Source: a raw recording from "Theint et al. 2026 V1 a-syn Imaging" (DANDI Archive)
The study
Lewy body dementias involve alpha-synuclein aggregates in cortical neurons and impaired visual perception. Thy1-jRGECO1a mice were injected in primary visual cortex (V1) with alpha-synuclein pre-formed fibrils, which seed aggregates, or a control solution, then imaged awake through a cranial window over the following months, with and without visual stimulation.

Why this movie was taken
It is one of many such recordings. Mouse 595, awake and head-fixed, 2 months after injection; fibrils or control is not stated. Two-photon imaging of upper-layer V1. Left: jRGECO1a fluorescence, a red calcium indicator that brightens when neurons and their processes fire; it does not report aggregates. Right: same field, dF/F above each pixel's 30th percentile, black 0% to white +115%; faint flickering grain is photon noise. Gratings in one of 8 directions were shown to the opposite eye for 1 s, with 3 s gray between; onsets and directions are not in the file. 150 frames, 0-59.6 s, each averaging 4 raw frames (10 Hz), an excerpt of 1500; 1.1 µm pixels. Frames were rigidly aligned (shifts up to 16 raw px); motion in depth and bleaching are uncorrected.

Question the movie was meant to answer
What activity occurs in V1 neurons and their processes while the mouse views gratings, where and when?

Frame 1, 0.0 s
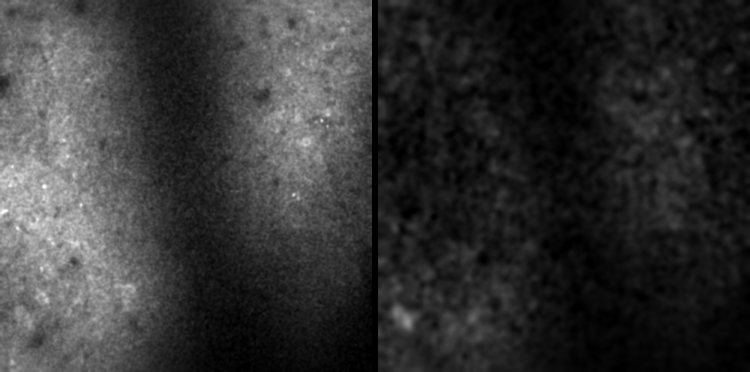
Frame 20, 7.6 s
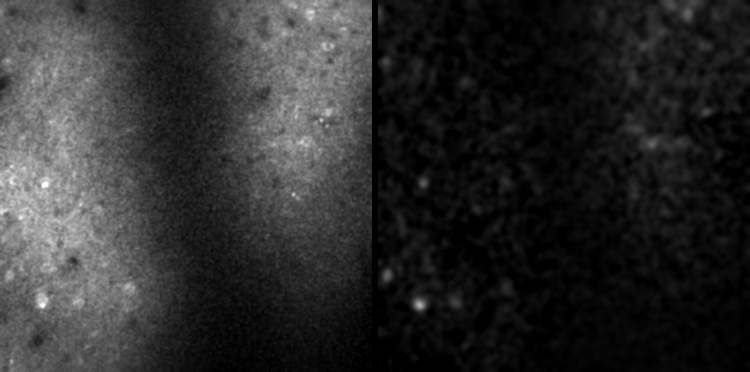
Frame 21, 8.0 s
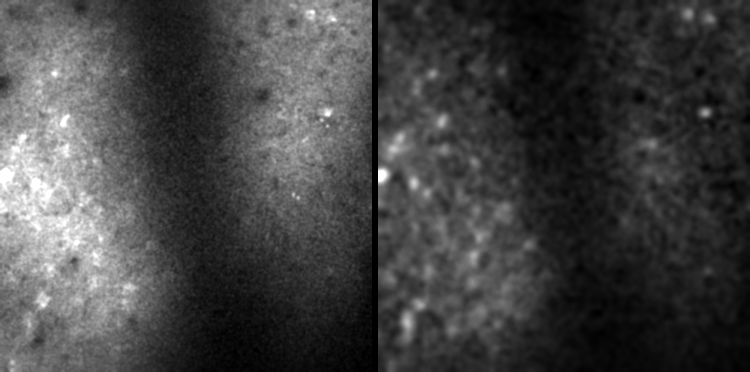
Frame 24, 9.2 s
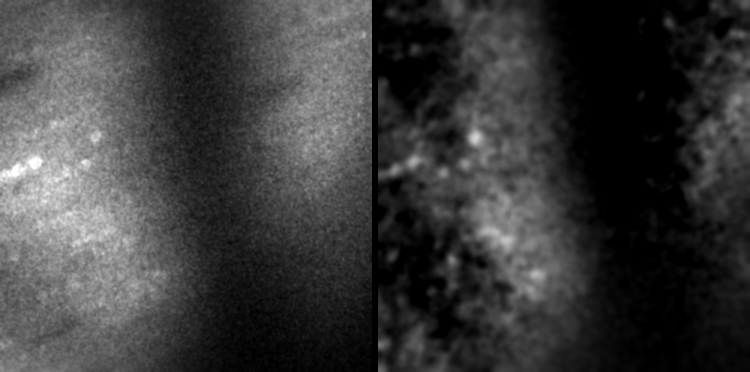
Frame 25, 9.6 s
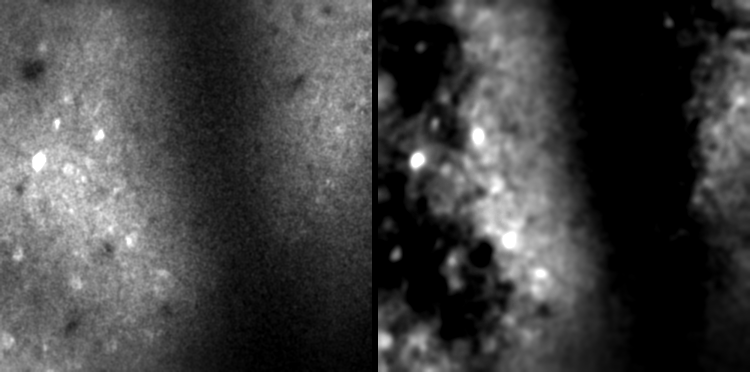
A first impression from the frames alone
Two neurons' answered beats may repeat every fourth stimulus (16 s), as orientation tuning under an ordered direction sequence would produce. Seen: the patch is clearest near 4 and 8, 20 and 24, 36 and 40 s. It is weaker near 0 and 32 s, weak near 28 s, and not evident near 16 or 44 s. The far-side neuron is bright near 4, 24, 28, 36, 40, 44 and 56 s, modest at 52.4 s, and only weakly raised near 20 and 32 s. Inference: folded on 16 s, the patch favours phases 4 and 8 and the far-side neuron favours 4, 8 and 12, as if the second preference were displaced by about one stimulus. Known: an orientation-selective cell answers a direction and its opposite. If the eight directions were shown in ordered 45-degree steps, opposites would fall four stimuli, or 16 s, apart. Tuning and stimulus order might therefore be recoverable without a log. Cautions: few cycles, selection of the pattern after the fact, a far-side miss near 8 s, off-beat flares at 30.0 and 41.6 s, and displaced tissue near 12, 48 and 56 s.

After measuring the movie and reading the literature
Grating responses repeat every 32, not 16, seconds
In 3 of 5 grating recordings the pattern of responding visual-cortex cells repeats every eight stimuli (32 s), as one fixed order of the eight directions would give; in this mouse the repeat is seen in the two cells picked by eye but not in the wider population, and the proposed 16 s repeat fits only one of those two cells.

The log that would settle the order is missing, and in this movie the wider population does not show the repeat. What follows is therefore partly inference.

A V1 neuron that prefers one grating direction will, if gratings come in a fixed order, answer the same places in every cycle. The first reader saw two cells that seemed to do this and proposed a 16-s cycle.

The beats are real. After local registration and surround correction both cells answer some 4-s beats strongly and others not at all. The patch answers 4, 8, 20, 24, 36, 40 and 56 s and is silent at 16 s; the neuron across the vessel answers 4, 24, 28, 36, 40, 44 and 56 s. Displaced tissue makes 12, 44, 48 and 56 s uncertain.

The 16-s period holds in 1 of 2 cells: lag-4 r is 0.62 for the patch and 0.02 for the far cell. Both repeat at 32 s, eight stimuli (r=0.82 and 0.67). These p values are nominal, since the cells were chosen by eye, and weaken when displaced beats are dropped.

I then tested the population where the pattern had not been found, shuffling beat order. Similarity is raised at lag eight in 3 of 5 grating movies: rec_16235785 and rec_16236165 (p=0.0003 each) and rec_16236213 (p=0.008). It is absent in both movies of mouse 595, this one (p=0.14) and rec_16236068 (p=0.33). At a stricter cell threshold only 2 of 5 pass. The spontaneous movie is negative at a sensitivity where injected 10% responses are found 36 of 40 times. Clean gray windows are negative in all five movies for their own cells, though the stimulus-selected cells of rec_16235785 keep a weak repeat there (p=0.037) and one spontaneous window reaches p=0.041. Weaker excesses at lags three and five remain unexplained.

Averaging four raw frames, a time-constant baseline and rigid alignment cannot create an eight-beat repeat. Whole-field brightness also repeats in three movies, but not in rec_16236165, where cells do.

Seen: an eight-beat repeat in two cells here and in populations of three other mice. Inferred: one fixed direction sequence driving tuned cells. Untested: the actual directions and order. Ordered 45-degree steps are not established, because lag-four population similarity is not raised overall (combined p=0.13), with hints in two movies only. Strong direction preference or a fixed scrambled order would both fit.

This is ordinary biology. Sequential eight-direction protocols are published (PMC9789112), as are pseudorandom ones (PMC6448874). The source paper could not be opened and may state the order. What is left is practical: some deposited recordings can be folded on 32 s without a log.

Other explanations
1) A 16-s cycle common to cells (ordered steps plus pure orientation tuning): about 10%. For: patch lag-4 r=0.62. Against: far cell r=0.02; no combined population effect.
2) Random order with chance alignment: about 5% for the dataset, about 25% if judged on the main movie alone, where the pattern was chosen after the fact and the population is null.
3) Motion, focus, averaging or projection artefact: about 3% for the whole pattern. Shifts are large at 9-17, 44, 47-49 and 54-58 s, but 17-44 s is still, and the three positive other movies have largest shifts of 2-7 raw px. One raw-frame average is 0.4 s, exactly 10 frames a beat, and the per-pixel 30th percentile is constant in time, so neither can create a repeat at eight beats. The excerpt (15 of about 37 beats) limits power.
4) Whole-field brightness that depends on direction (screen light): about 5%. For: whole-field beat amplitude repeats at lag 8 in the main movie (r=0.75, 5 pairs), rec_16235785 (0.66) and rec_16236213 (0.55). Against: -0.28 in rec_16236165, which still has the cell repeat; cells are divided by their surround and differ in their beats.
5) Slow network or arousal rhythm: about 3%; the single spontaneous clip lacks it.

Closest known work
Nearest: PMC9789112 (opened, passages): awake mouse V1, two-photon, eight directions in sequential 45-degree order. Same: repeating eight-direction sequence and direction tuning. Differs: 4-s gratings, 10-s gray, GCaMP6f, Shank3 mice, order known. Left as new: only that the repeat is readable from these deposited files without a log.
PMC6448874 (opened, passages): eight directions in pseudorandom order unique to each experiment; such an order would give no 32-s repeat.
PMC9981605 (opened, passages): random against predictably rotating orientations in V1; 4 Hz, no gray, about prediction.
PMC8643497 (opened by search terms): cortical alpha-synuclein model; matches for grating, orientation or visual only in references.
PMC7574469 (opened, passages): visual responses in Angelman mice; no comparable inference seen.

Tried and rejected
Population 16-s periodicity: not supported overall; rec_16236213 gave p=0.0045 in a check before a missing baseline was fixed, then 0.0626 at top 40 and 0.026 at top 20.
Main-movie population lag-8 (p 0.01-0.04): withdrawn; it rested on the 0 s/32 s pair and beat 0 has no baseline (p=0.25 without it or its partner; 0.21 and 0.14 with baselines). rec_16236068 lag-8: p 0.0045-0.42 depending on threshold, 0.077-0.40, 0.079-0.46: not accepted.
Off-beat controls that came out positive: rec_16235785 p=0.0045, in a window whose baseline included the response tail; its ON cells in a clean gray window still give p=0.037. One spontaneous-movie window gave p=0.041; others in that movie were null.
Other lags, combined over five movies: lag 3 p=0.0016 and lag 5 p=0.043, smaller than lag 8, post hoc and unexplained; main movie lag 5 p=0.018.
Shared order across movies: 1 of 10 pairs below 0.05, not enough. A check failed on an import; the spontaneous values in a check are void (no cells).

